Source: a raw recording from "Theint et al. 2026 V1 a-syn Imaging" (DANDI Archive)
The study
The authors inject primary visual cortex (V1) of Thy1-jRGECO1a mice with alpha-synuclein pre-formed fibrils, which seed aggregates like those of Lewy body dementias, or with a control solution. They image the awake mice through a cranial window over the following months and ask how the pathology affects spontaneous and visually evoked activity.

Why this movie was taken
It is one of many recordings, here with drifting gratings 4 months after injection; the file does not say which injection this mouse got. Two-photon imaging of upper-layer V1, head-fixed. jRGECO1a is a red calcium indicator that brightens when neurons and their processes fire; it does not show aggregates. Left: fluorescence, fixed contrast. Right: dF/F over each pixel's 30th percentile, 0 to +84%, smoothed; faint flickering grain is photon noise. By protocol, gratings in one of 8 directions were shown to the opposite eye for 1 s, with 3 s of gray between; onsets and directions are not in the file. Excerpt: 600 of 1500 raw frames (10 Hz), 4 averaged per frame (0.4 s), 0 to 59.6 s, 1.1 µm pixels. Rigidly aligned; motion in depth and bleaching uncorrected.

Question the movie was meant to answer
Which neurons, if any, change fluorescence during grating presentation, when, and how strongly?

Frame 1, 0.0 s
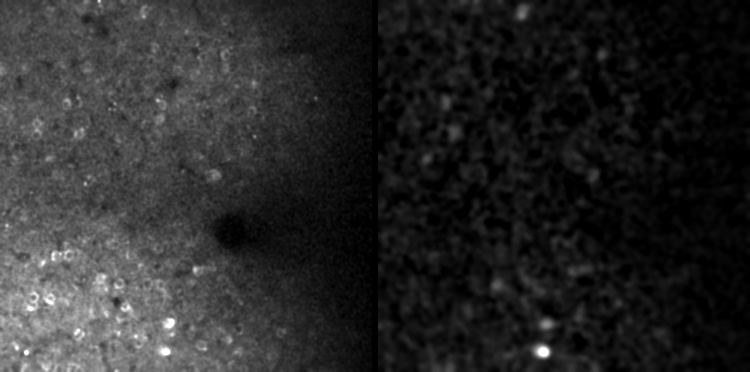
Most of these upper-layer V1 neurons are near their resting calcium level, while a small minority is active. The labelled cells are probably mainly layer 2/3 pyramidal neurons. Many somata appear as rings because jRGECO1a fills the cytoplasm and is largely excluded from the nucleus, and the haze between them is neuropil, the unresolved dendrites and axons. The round dark gap is probably a blood vessel, which contains no indicator. The dim flank beside it may reflect shadowing or poorer optical access, so weak signal there is not evidence of silent neurons.

When a neuron spikes, calcium enters through voltage-gated channels and jRGECO1a brightens within a fraction of a second, then fades more slowly. In mouse V1, many such cells respond to a preferred grating direction or orientation, and inhibition helps keep firing sparse. The gratings test which cells are driven here; alpha-synuclein pathology might alter that drive, but this mouse's injection is unknown.

One soma in the brightly labelled region is already well above its own baseline, and a close neighbour is moderately raised. A few others are faintly elevated. This could be spontaneous firing, a visual response, or calcium left from spikes before the excerpt began; one frame cannot distinguish these.

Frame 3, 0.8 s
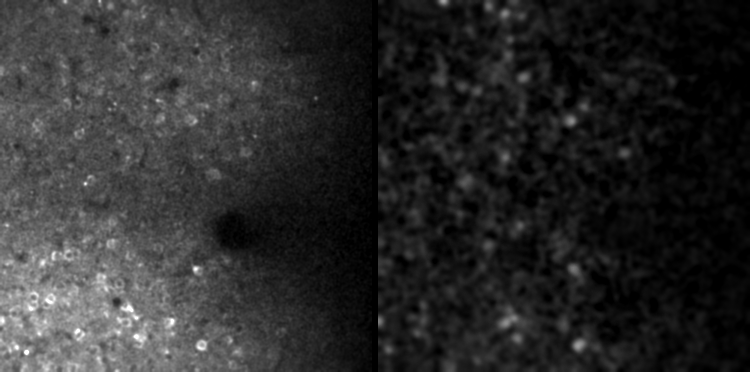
The apparent activity passes to a different sparse set of neurons rather than spreading through the population. The soma that was strongest at the start has lost about two thirds of its rise by 0.4 s and is near baseline by 0.8 s; its moderately raised neighbour falls too. Meanwhile one soma just below the vessel and another deeper in the brightly labelled region rise to about +35 to +40% and stay raised through 0.8 s, as does a small cluster nearby. These persistent rises fit brief spiking that loads the cytoplasm with calcium faster than pumps clear it. In the upper field, one soma is raised only at 0.4 s and others only at 0.8 s.

The strongest cell's loss is an ordinary decay for this indicator: in Thy1-jRGECO1a lines the signal halves in roughly 0.11 to 0.18 s [PMC6181368]. The rings of the inactive cells keep their pattern, so no shift in depth is needed to explain it, and the first frame's bright soma can be read as recent spiking. Without grating times, this scattered turnover cannot yet be called a visual response.

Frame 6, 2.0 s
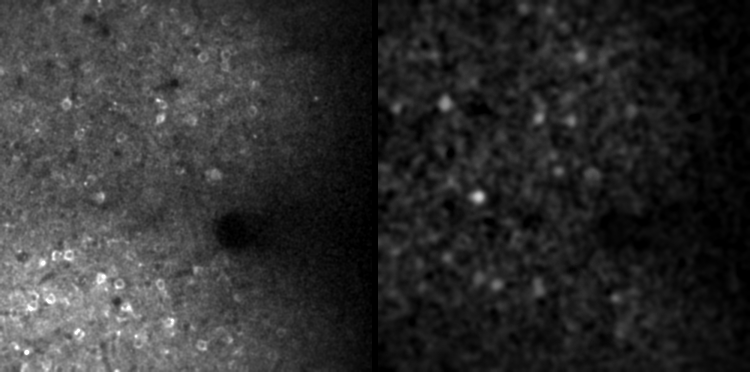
One upper-field neuron fires the clearest event so far, probably a short burst of spikes. Only modestly raised at 0.8 s, its soma brightens sharply by 1.2 s, holds through 1.6 s and is mostly back down by 2.0 s. That course fits rapid calcium entry followed by extrusion and buffering, and because its near neighbours stay low at 1.2 s, a shift of the whole plane explains it poorly. A soma beside it rises at 1.6 s and stays raised as the first fades, so their activity overlaps without being synchronous. The two persistent cells from the last note decay.

The neuropil also changes: it dips at 1.2 to 1.6 s and is above its earlier level at 2.0 s, when two more somata appear. Weaker shared input followed by stronger input would do this. The dim flank follows in proportion, however, so a change in overall brightness cannot be separated from it, while the unchanged pattern of resting rings makes a depth shift unlikely. A grating might drive some of these cells, but sparse, staggered onsets are equally compatible with spontaneous firing.

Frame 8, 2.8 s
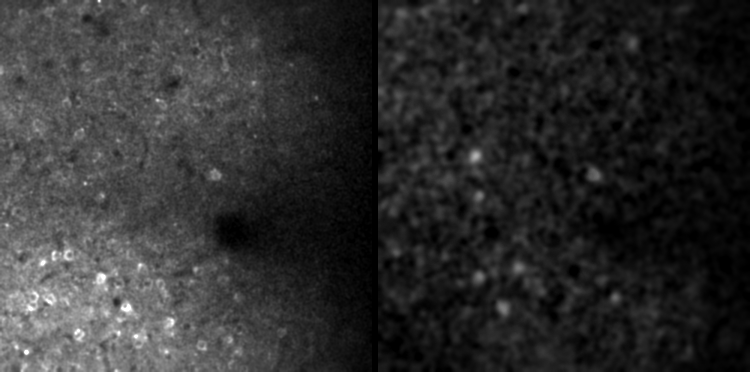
A brief, broader episode of activity probably crosses this patch of V1 at 2.4 s. The brightest newcomer from 2.0 s climbs to the strongest signal so far, several nearby somata and others in the brightly labelled region rise with it, and the field as a whole is about 13% brighter than its average. Shared synaptic input could load dendrites and axons with calcium while bringing only some cells to spike. That newcomer's further rise makes spiking likely.

By 2.8 s the neuropil and most somata have dropped. One neighbour of the strongest cell stays clearly raised, as does the soma above the vessel, already faintly up at 2.0 s; these fit slow calcium clearance or continued firing. The strongest cell's near-collapse within 0.4 s is what jRGECO1a does when firing stops, since that interval spans two or more half-decays [PMC6181368]. The dim flank brightens as much as the rest, so part of the diffuse lift may be a whole-field brightness change; the individual somata stand out above it. A grating response is plausible, but an arousal- or movement-related event would look similar.

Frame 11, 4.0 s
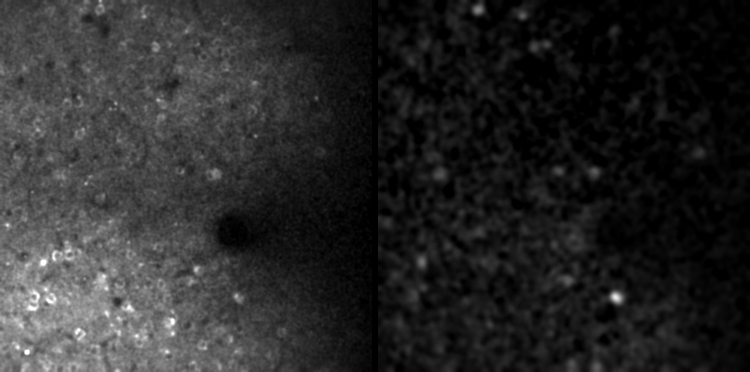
The broader episode ends, and activity returns to a few neurons firing at separate times. The neuropil stays modestly raised through 3.2 s, then drops by 3.6 s and remains low, as expected if shared synaptic input has stopped and calcium is being cleared from dendrites and axons. The neighbour of the earlier strongest cell holds through 3.2 s before fading, while the soma above the vessel declines more gradually, consistent with calcium extrusion after spiking or some continued firing.

One soma below the vessel took part in the episode, at about +47% at 2.4 s, and had nearly recovered by 3.2 s. It is weakly raised again at 3.6 s and brightens sharply, to about +80%, at 4.0 s without a matching neuropil rise, so it probably fired a second, separate burst of its own. Two weaker somata, one beside the fading cell above the vessel, stay raised from 3.2 to 4.0 s.

The neuropil drop extends into the dim flank, so it is partly a fall in overall brightness; the resting rings keep their pattern. One late burst does not establish a grating response.

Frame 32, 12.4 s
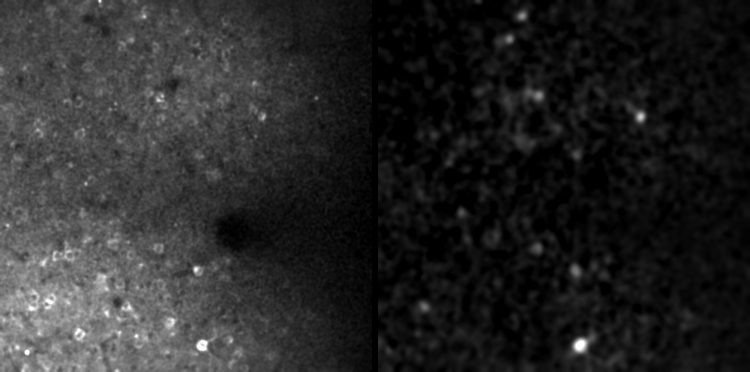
V1 activity stays sparse and keeps changing hands, but some of it now follows a 4 s rhythm, the length of one grating cycle. The small soma just below the vessel rises by about 40% at 0.4, 4.4, 8.4 and 12.4 s, and the soma well below the vessel, raised at 0.4 to 0.8 s and again at 4.8 s (about +40%), fires its strongest burst yet from 11.6 s, reaching about +78% at 12.4 s. A faint brightening at 0.4, 4.4, 8.4 and 12.4 s appears even inside the vessel, which holds no indicator; it is probably stray light from the stimulus screen and so marks a fixed point in each cycle. Repeated rises at that point suggest visual drive.

Other neurons fire once in this stretch. Two upper-field somata peak together at 6.0 s, another upper-field soma and one below the vessel at 6.8 s, and a further one at 11.6 s. An upper-field soma raised at 9.6 s peaks at 10.0 s and is near baseline by 10.8 s, and a second, at the upper edge, vanishes with it; both fit a short spike burst followed by calcium clearance. The cell that burst at 4.0 s is back near baseline.

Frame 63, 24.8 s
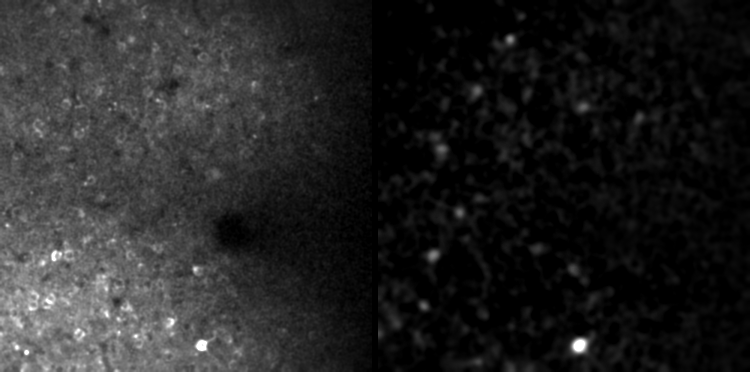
The neuron well below the vessel fires once per grating cycle with remarkable regularity: its burst that began at 11.6 s peaks near 12.8 s, and it bursts again at 16.8, 20.8 and 24.8 s, each time to about +90%. Between bursts it returns close to baseline, for instance from 22.4 to 24.0 s, before rising weakly at 24.4 s and sharply at 24.8 s. Four strong bursts 4 s apart, each just after the faint field-wide brightening that recurs every cycle, fit a visual response far better than spontaneous bursting. The small soma just below the vessel also rises again at 16.4, 20.4 and 24.4 s. Which direction was shown in each cycle is unknown, so tuning cannot be judged.

Other neurons follow their own courses. A soma in the brightly labelled region bursts at 13.2 s, and two upper-field somata flash together at 19.6 s. Another upper-field soma, about +40% at 21.2 s, falls by 22.0 s and partly recovers at 22.4 to 23.2 s, so it probably kept firing. A soma in the brightly labelled region peaks at 23.2 to 23.6 s and is still raised at 24.8 s.

The field-wide drop at 21.2 s also dims the flank, while the resting rings keep their pattern, so it is a brightness change rather than loss of focus.

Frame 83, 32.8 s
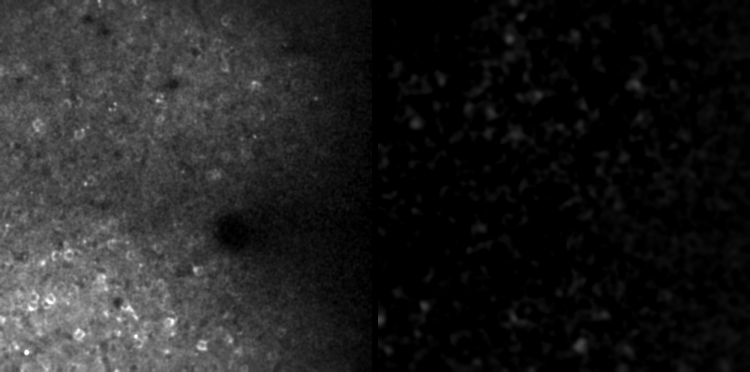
By 32.8 s this patch of V1 is close to its resting calcium level, after another series of brief events in separate neurons. The burster well below the vessel keeps its timing but not its strength: it rises only about 20% at 28.8 s and 45% at 32.4 s, against about 90% at 24.8 s. A direction-tuned cell would respond this unevenly as the grating direction changes, though ordinary trial-to-trial variability could do the same.

The strongest new burst comes from an upper-field soma that flashed at 11.6 s: it more than doubles its fluorescence from 26.4 to 27.2 s and is nearly down by 28.0 s, so it fired for about a second. A soma in the brightly labelled region, moderately raised at 24.8 s, is low at 29.2 s, peaks at about +60% at 29.6 s and is nearly down by 30.4 s, as expected for calcium clearance. An upper-field soma is raised from 29.2 to 29.6 s, so the two overlap; a third peaks later, at 30.4 s.

The whole field, flank included, dims by about 13% at 25.2 s and recovers over two seconds. The diffuse lift at 32.4 s reaches the dim flank and vanishes within 0.4 s; it coincides with the recurring brightening seen once per cycle, probably screen light, and is not evidence of shared input.

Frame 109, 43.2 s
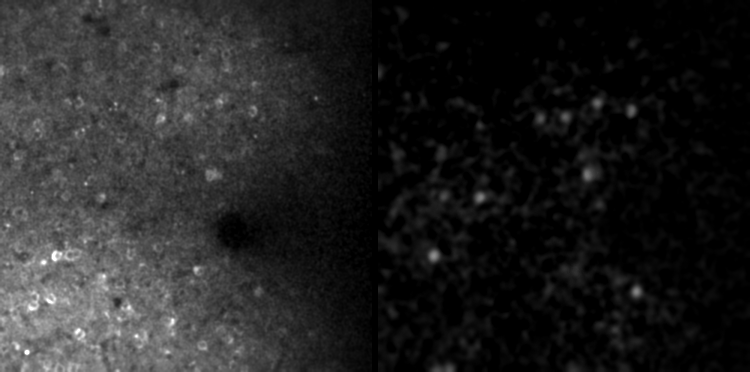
Two neurons now show contrasting firing patterns. The burster well below the vessel returns at full strength, to about +80% from 36.0 to 36.4 s, and is back near baseline by 37.6 s; it skips the next grating cycle, near 40.8 s. Keeping the cycle's timing while changing in strength fits a visual response that depends on the grating shown, although trial-to-trial variability is possible.

The neuron at the upper edge of the brightly labelled region bursts off that rhythm. It rises to about +50% at 35.2 s, together with an upper-field soma, and is raised again at 36.0 s. It rises sharply at 39.6 s, fades through 40.8 s and is near baseline at 41.2 s, then is strongly raised at 42.4 and 42.8 s and already falling at 43.2 s. Intervals of about 3 and 4 s cannot all mark the same point in the grating cycle, so spontaneous bursting is the simpler reading.

The diffuse signal at 42.4 s is a recovery: the whole field and flank had dimmed by about 10% at 41.2 to 41.6 s. By 43.2 s a wider group is weakly raised: a row of upper-field somata, the cell just above the vessel and one below it. Shared synaptic input could recruit them.

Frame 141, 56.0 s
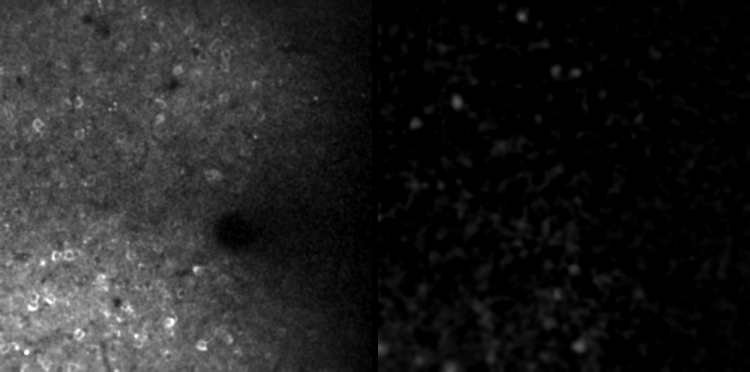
Activity still passes between small groups of V1 neurons, and most of the patch is near resting calcium again by 56.0 s. The burster well below the vessel fires again at 44.8 s, at about +60%, but rises only weakly near 48.8 and 52.4 s, so it keeps its place in the grating cycle with varying strength. The upper-edge neuron bursts at 44.8 and 50.8 s, off any fixed rhythm. Two upper-field somata light up at 45.6 s, the stronger one lasting through 46.0 s, and the other fires its own strong burst at 51.6 s.

An upper-field soma is high at 52.8 s, dips at 53.2 to 53.6 s, is high again at 54.0 s and nearly gone by 55.2 s, as separate spike bursts would produce. A soma near the edge of the upper field and one below the vessel peak at 54.4 s. By 54.8 s the neighbour of the upper-edge neuron bursts, at about +60%, and the upper-edge neuron itself rises more weakly at 55.2 s. Shared input could recruit both, though their onsets differ by about 0.4 s; their fall by 55.6 s fits the indicator's fast decay.

The field-wide lift at 52.4 s reaches the dim flank and vanishes within 0.4 s. It falls at the cycle's recurring brightening, probably screen light, and does not report shared input.

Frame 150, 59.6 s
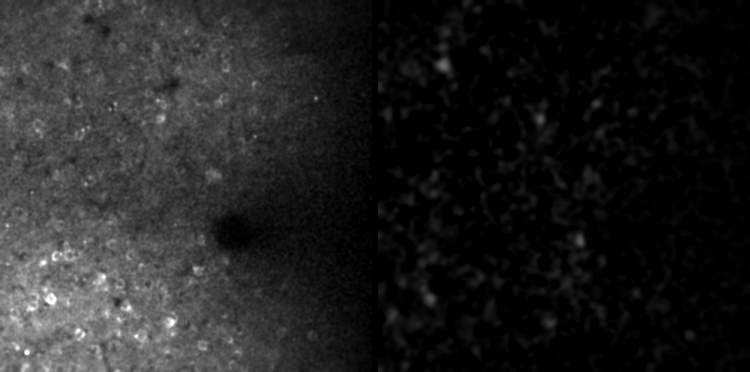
Three neurons in this patch of V1 fire strong bursts in turn before most of it settles near resting calcium. The recurrent burster well below the vessel goes from modestly raised at 56.0 s to about +90% at 56.8 s, along with the short process, probably a dendrite, that lights up with it in its earlier strong bursts. It is still about +60% at 57.2 s and nearly down by 57.6 s. This burst again falls at the same point in the 4 s grating cycle. A soma in the brightly labelled region is strong from 57.6 to 58.0 s and weaker at 58.4 s. By then the upper-field soma that fired repeatedly between 52.4 and 54.8 s is brightest; it more than doubles its fluorescence by 58.8 s, declines at 59.2 s and is only faintly raised at 59.6 s, as expected for calcium clearance. Each outshines its neighbours, so spiking explains it.

A diffuse lift, limited to the upper field at 57.6 s, is broader at 58.4 s and gone by 59.2 s. It is weakest in the dim flank, so shared synaptic input is plausible.

The excerpt thus shows sparse, strong firing in which some neurons keep to the grating cycle and others do not. A visual response is likely for the cycle-locked cells; their tuning and any pathology effect cannot be inferred without grating directions and the injection.

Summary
Each V1 neuron reports its own spiking: calcium enters during a burst, jRGECO1a brightens, and the signal fades within about a second as firing stops and calcium is cleared. Throughout the minute only a few somata are strongly raised at once, and activity passes between them, yet part of it keeps to the 4 s grating cycle. One soma well below the vessel is the clearest case: it is raised at 0.8 and 4.8 s, bursts at 12.8, 16.8, 20.8 and 24.8 s, responds weakly or moderately at 28.8 and 32.4 s, and bursts again at 36.0, 44.8 and 56.8 s. The kymograph follows a different neuron, at the upper edge of the brightly labelled region. It has only brief rises at 3.2 and 10.8 s before about 22 s, then bursts near 23.5, 29.6, 35, 39.6, 42.5, 44.8, 50.6 and 55 s, without a regular cycle. A broader lift at 2.4 s, with neuropil and several somata, could be shared synaptic input. A faint field-wide brightening every 4 s (0.4, 4.4, 8.4 s and so on), present even inside the vessel, is probably stray screen light. Other field-wide dips and lifts change overall brightness without changing the pattern of resting cells, so motion in depth is not needed to explain the cellular events. By 59.6 s most of the patch is near rest.

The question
The movie answers this in part. Many neurons change with the grating cycle: about 45 of 110 active sites carry clear 4 s rhythmicity, against none in two black-screen recordings of the same mouse made at earlier ages. Two other mice viewing gratings show the rhythm too. Visual drive is therefore likely for these cells, although movement or arousal triggered by the stimulus could contribute. They peak mostly either at 0.4 to 1.2 s or at about 2 to 3.2 s in the clip's 4 s cycle, so stimulus and gray-period responses may both be present; the exact grating onset is not recorded. The burster reaches about +90% over its surroundings in its best cycles and little or nothing in others; other rhythmic cells, such as the one just below the vessel, rise by about 40% or less. Directions are missing, so tuning cannot be measured. One recording with unknown injection says nothing about a pathology effect.

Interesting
1. The neuron well below the vessel fires at nearly the same point of the grating cycle across the minute, but its strength varies from nothing to about +90%. A direction-tuned visual response explains this best (moderate to high confidence for stimulus locking, low for tuning, since variability or adaptation could also change its strength). Test: sort its responses by grating direction.

2. The upper-edge neuron moves from occasional brief rises to repeated bursting after about 22 s, at irregular intervals of about 2 to 6 s. Its resting ring is visible throughout, so this is a real change in firing (moderate confidence), and it is at most weakly tied to the grating cycle. A change in arousal or excitability is a guess. Test: compare with pupil and running.

3. Rhythmic cells fall into an early and a late group within the cycle. The late group could be offset responses, rebound after the grating, or activity suppressed during it (low confidence). Test: align each cell to recorded grating onset and offset, and repeat with a longer grating.

